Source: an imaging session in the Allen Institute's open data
# The picture on the screen sets how strongly running recruits VIP cells

A mouse starts to run, and the VIP interneurons of its visual cortex switch on. That familiar result held in this session only with a large qualification. Under three of the eight photographs being flashed at the mouse, the start of a run raised the cells' calcium signal three to four times as much as under three others, although the mouse ran equally fast. Each photograph held the local VIP population at a typical level, and that level lasted through the grey gaps between flashes. The brief response to each flash was a small ripple on top.

These are observations from 14 cells in one mouse, on its second day with these images and with no reward on offer. The mechanisms suggested below are interpretations, because no other cell type was recorded.

## The cells and the experiment

VIP cells are inhibitory neurons named for the vasoactive intestinal peptide they make. Other work has shown that they mainly inhibit somatostatin interneurons, which in turn inhibit pyramidal cells, so VIP activity can loosen a brake on the cortex. Somatostatin cells inhibit VIP cells in return. Running excites most VIP cells, probably in part through acetylcholine, although during visual stimulation it excites somatostatin cells too (Pakan et al., 2016, eLife). High-contrast gratings suppress many VIP cells while driving their somatostatin rivals (Millman et al., 2020, eLife). VIP cells therefore sit where the animal's state meets the content of the scene.

The cells here lay 175 µm deep, in layer 2/3 of the primary visual cortex of an adult male mouse, and carried the calcium indicator GCaMP6f. Eleven of the 14 look like cell bodies. Three may be pieces of dendrite or axon, but are called cells here for brevity.

The mouse had been trained, with other pictures, to lick when a repeating image changed. On this day it only watched, and it had met these eight images in just one earlier session. For an hour, an image appeared for 0.25 s, followed by 0.5 s of grey. The image typically changed after 9 s, 352 times in all, and 174 flashes were left out. Five minutes of blank grey screen came before and after, and a film closed the session. The mouse ran for 62% of the hour, in 147 bouts, averaging 27 cm/s when running.

Activity is given as percent fluorescence above a cell's quiet baseline, and differences as percentage points. Unless stated otherwise, it is the mean of all 14 cells. Error bars and bands in the figures are standard errors.

## 1. Each image holds the population at a typical level

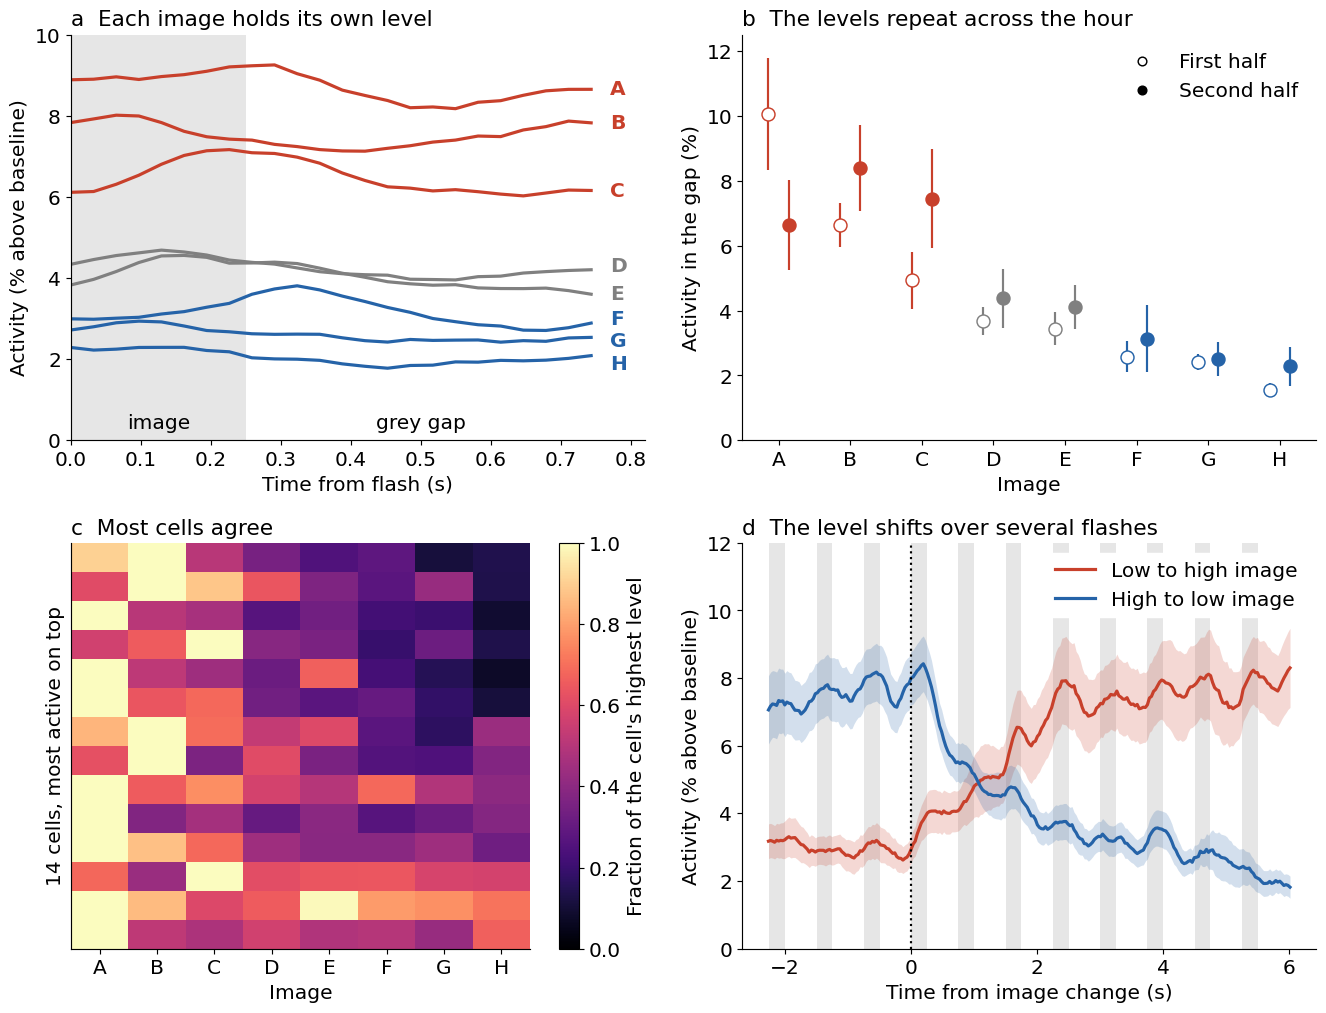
Late in the grey gap, when the screen looked the same whichever image was being repeated, VIP activity ranged from 8.4% under one image to 1.9% under another. The images are lettered A to H in that order. The three "high" images, A to C, averaged 7.3%, and the three "low" images, F to H, averaged 2.4%. Within a flash cycle, the average population signal moved by only 0.4 to 1.1 points (panel a). The levels are themselves averages: image identity explained about a fifth of the variation from one stretch of repeats to the next.

The grouping was reproducible, although the order within it was not, and image A slipped from first place to third. The top three and bottom three images of the first half hour were the same in the second, where they gave 7.5% and 2.6% (panel b). The cells also largely agreed with one another (panel c). Eleven of the 14 were reliably more active under the high images, and none showed the reverse. One very active cell supplied a third of the difference, but the others still averaged 5.4% against 2.2%. Each kept some preferences of its own: a cell's image profile in one half hour correlated at 0.72 with its own profile in the other half, and at 0.43 with those of its neighbours.

Behaviour does not account for this. Running speed, pupil size and eye position did not differ detectably between images, and allowing for them and for sideways brain movement left a range of 8.2% to 2.0%. The pattern held for the 11 clear cell bodies alone. The surrounding mesh of VIP fibres showed the same ordering at a tenth of the size, which is too faint to explain the cells' signals and suggests that the effect reaches beyond these 14.

The previous image lingered (panel d). After a change, the new image had about 40% of its full effect after one flash, 55% after two and 85% after three. The old image was still detectable 2 s after the change and had faded by about 4 s. Some of this lag belongs to the calcium signal, whose large transients took about 0.6 s to halve, so firing probably shifts faster than the figure suggests.

A plausible cause is that some images drive this patch of cortex, and its somatostatin cells, harder than others. Pooled inhibition would then push most VIP cells down together. Consistent with this, no image lifted the population above its blank-screen level. During running, that level was 10.8% before the flashes and 11.7% after them, against 10.3% under image A and 2.4% under image H. The images seem to differ mainly in how much they suppress. The pictures themselves were not available, so local contrast is only a guess at the feature responsible.

## 2. The image scales the response to running

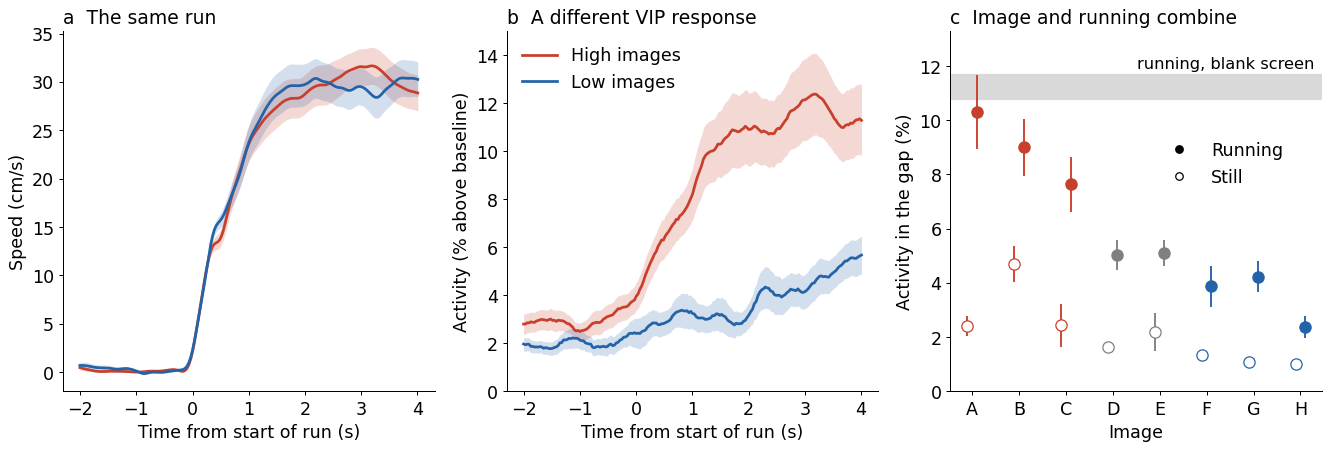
Across the hour, activity averaged 6.4% during running and 2.4% at rest. Eleven cells were reliably more active during running, and none was reliably less active. Speed hardly mattered once the mouse was moving: activity was 6.3% at 5 to 15 cm/s and 6.6% above 45 cm/s. This resembles the on-or-off running signal carried by cholinergic axons in visual cortex (Yogesh and Keller, 2024, eLife), which makes them one candidate source.

What running achieved depended on the picture. Fifty-two sustained runs got under way during high images and 52 during low images. Both sets averaged 29 cm/s, with similar widening of the pupil. Over the first few seconds, VIP activity rose by 8.1 points under high images and by 2.0 under low images (panels a and b). Runs varied so much that the true ratio could lie anywhere from about two to eight. The medians, 4.6 and 0.8, show that a few large events did not create the difference.

In steady conditions, too, the two influences did more than add (panel c). Running took activity from 3.3% to 9.0% under high images and from 1.2% to 3.4% under low images. That looks like a near tripling in each case, but the lowest level is hard to tell from silence, so the gains in points are firmer than the ratios. A mouse at rest under the high images, especially B, had about as much VIP activity as a mouse running under the low ones.

A firing threshold could produce this. If an image holds VIP cells far below threshold, the same running input yields few extra spikes. The indicator, which responds disproportionately to clusters of spikes, could exaggerate or even mimic the interaction. It would not by itself make one image differ from another.

## 3. Single flashes excite some cells and suppress others

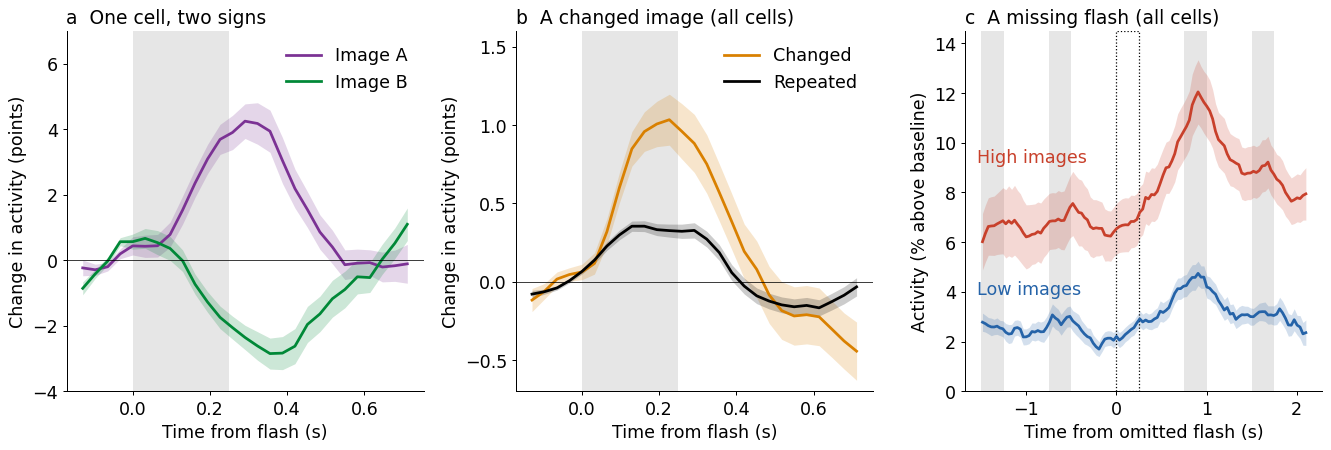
On the fast time scale, the cells were more individual. Ten were briefly excited by at least one image, and three were suppressed by at least one, including two of those ten. Three had no reliable response to any single image. The clearest excitations peaked 0.16 to 0.32 s after the image appeared, at 2 to 4.5 points.

One cell was suppressed by six of the eight images and climbed back during the gaps. Another changed sign with the picture, rising by about 4 points after image A and falling by nearly 3 after image B (panel a). "Excited" and "suppressed" thus describe a pairing of cell and image, and need not mark two kinds of VIP cell.

The population's brief response to an image did not predict the level that image maintained (the correlation was near zero, though across only eight images). Image B held the second-highest level while its flashes caused a small dip. Judged only by the jump from just before each flash, B would seem to be among the least effective images. One possible explanation is two overlapping inputs: fast, selective excitation from nearby pyramidal cells, and broader inhibition whose effect outlasts the flash.

## 4. A changed image gets one extra pulse

The first flash of a different image raised population activity by 0.88 points, against 0.32 for a well-repeated image (panel b above). The advantage was gone by the second flash. It survived allowance for image identity, running and pupil size, and it occurred with no water on offer.

The effect was uneven. Two cells, one of them possibly a dendrite or axon, each gained nearly 2 points and together supplied about half of it. The other twelve shared a weaker version. The same two also responded at least twice as strongly to an unchanged image when it followed an omitted flash, although the ramp described next may inflate that comparison. A pause and a change both let recently used synapses rest, so recovery from adaptation could explain both. These data do not require a dedicated change detector.

## 5. A missing flash releases a ramp, but the image's level survives

When a flash was left out, activity climbed through the lengthened gap, gaining 2.1 points on average across 163 isolated omissions. Nine cells rose, one fell and four did not change. The climb began at about the time the flash was due and turned over roughly 0.15 s after the next real image arrived (panel c above).

The ramp did not depend on running. It measured 2.6 points at rest and 2.0 during running, with no reliable difference, and omissions caused no detectable change in speed or pupil. Running therefore does not amplify everything these cells do. A simple threshold or the indicator should have enlarged the ramp during running, so neither may be the whole explanation for the interaction described earlier.

Nor did an omission erase the preceding image. After a second or more of grey, activity stood at 9.3% following high images and 3.6% following low ones. The two curves rose and stayed apart. If the image level were merely leftover fluorescence from the last flash, they should have been converging. Something in the cells or their circuit probably carries the image's influence for over a second.

In mice performing the task, Garrett et al. (2020, eLife) found that novel images drive VIP cells, whereas familiar images suppress them and bring out omission ramps. After only one earlier session with these images, this population showed both features: modest excitation by flashes and a clear ramp. One session cannot separate growing familiarity from the effect of passive viewing.

The ramp need not be a prediction error. Three cells were already climbing during ordinary gaps. Electrical recordings in the same task found that visual cortical neurons simply continue their between-image ramps through an omission (Nitzan and Buzsáki, 2025, Science Advances). Gradual recovery from suppression would fit the present data.

## 6. Rare shared bursts sweep through the population

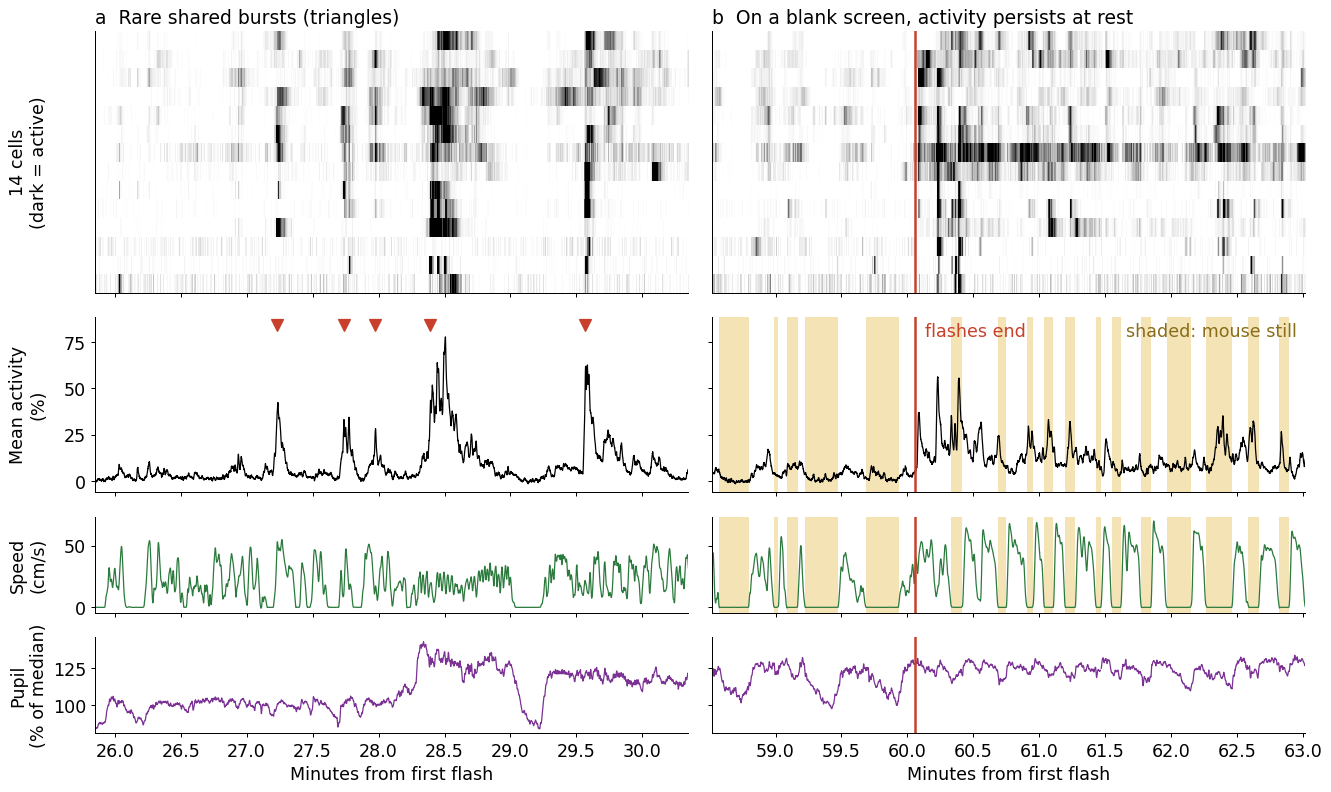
Twenty-two times in the hour, at least half of the cells were simultaneously in the top 2.5% of their own activity (panel a). These bursts typically lasted about a second, and the longest lasted 12 s. Their median peak was 37%. Together with their rise and decay, they took up 3% of the hour and held half of the variance of the population signal, as the largest events in a spiky signal often do.

Bursts favoured running and a high image. Nineteen began during running, against 14 expected by chance. The pupil had widened by 7% on average over the preceding seconds, little more than the 4 to 5% usual at the same stage of a run. Sixteen began under the high images, which filled 38% of the time. Three began under the low images, which filled 36%. The image levels were not just a product of bursts, since the same three images stayed on top without them.

Only one burst came in the first 15 minutes. The pupil widened by about 30% over the hour, so growing arousal may have favoured the later ones. Bursts were also about four times as frequent on the blank screens as during the flashes.

The largest burst of the hour suggests how arousal and image might combine, though it is a single event. About 28 minutes in, the pupil abruptly widened by a quarter during low image F, and VIP activity reached about 13%. Five seconds later, image A came on. Activity passed 45% within about two seconds and went on past 70%.

Much of the shared activity remains unexplained. Only 20 of the 147 running bouts contained a burst. Cells reached burst-level coincidence more than ten times as often as independent cells would under the same image, running and pupil conditions. Stimulus and behaviour together predicted 31% of the population's variance in held-out stretches, and removing their influence lowered the average correlation between cells only from 0.33 to 0.28. Sideways brain movement at burst onset was typically under a micrometre.

The cells behaved mostly as one loose group. Pairs closer than 100 µm were somewhat more correlated than pairs over 200 µm apart (0.37 against 0.25), a trend that could be chance among so few cells. A shared neuromodulatory pulse could produce the bursts. So could the mutual inhibition between VIP and somatostatin cells, in which a small VIP advantage silences the opposition and grows. Both remain guesses.

## 7. When the flashes end, resting no longer quiets the population

In the last 15 minutes of flashes, activity fell from 7.3% during runs to 3.7% in the first seconds of the pauses that followed. On the closing blank screen, that drop disappeared: runs gave 11.2% and the 18 pauses gave 14.4% (panel b above). The apparent reversal came mostly from the one very active cell, and the other 13 were about equally active in runs and pauses. The rise in resting activity was widespread, and reliable in ten cells. The cells also parted ways. Two were now reliably more active during pauses, while two still preferred running.

This was unexpected, because VIP cells usually follow running in darkness, on a grey screen and during visual stimulation (Pakan et al., 2016). Arousal may contribute. On the closing blank screen the mouse ran faster, its pauses were shorter (about 5 s against 9 s), and its pupil was 10% wider during them. Yet the eight pauses during flashes with a nearly comparable pupil averaged only about 6%. Activity also jumped from 4% to 17% in the seconds after the last flash, while the pupil held steady.

The opening blank screen points the same way. Its five usable pauses gave 7.2%, against 2.0% early in the flashes, despite a slightly smaller pupil. Removing images therefore seems to raise resting activity by itself. However, activity there still tended to be higher during running. The complete loss of the running effect may have needed both a blank screen and an animal that stayed aroused when it stopped.

## What this suggests about the circuit

In this patch of cortex, the scene and the animal's state had comparable control over VIP cells. Moving from low to high images added about 5 points to their activity, and moving from rest to running added about 4. Changes and omissions added smaller, briefer signals.

If VIP firing follows these calcium signals and releases pyramidal cells from inhibition, then running does not deliver a fixed dose of that release. The dose would depend on what the local cortex has seen over the last second or two. One guess is that arousal boosts the cortex most where the scene drives it weakly, in line with the proposal that VIP cells enhance weak stimuli (Millman et al., 2020). That idea can be tested. Somatostatin cells in the same patch should rank the eight images in roughly the opposite order, and a patch viewing another part of the pictures should have a different ranking.

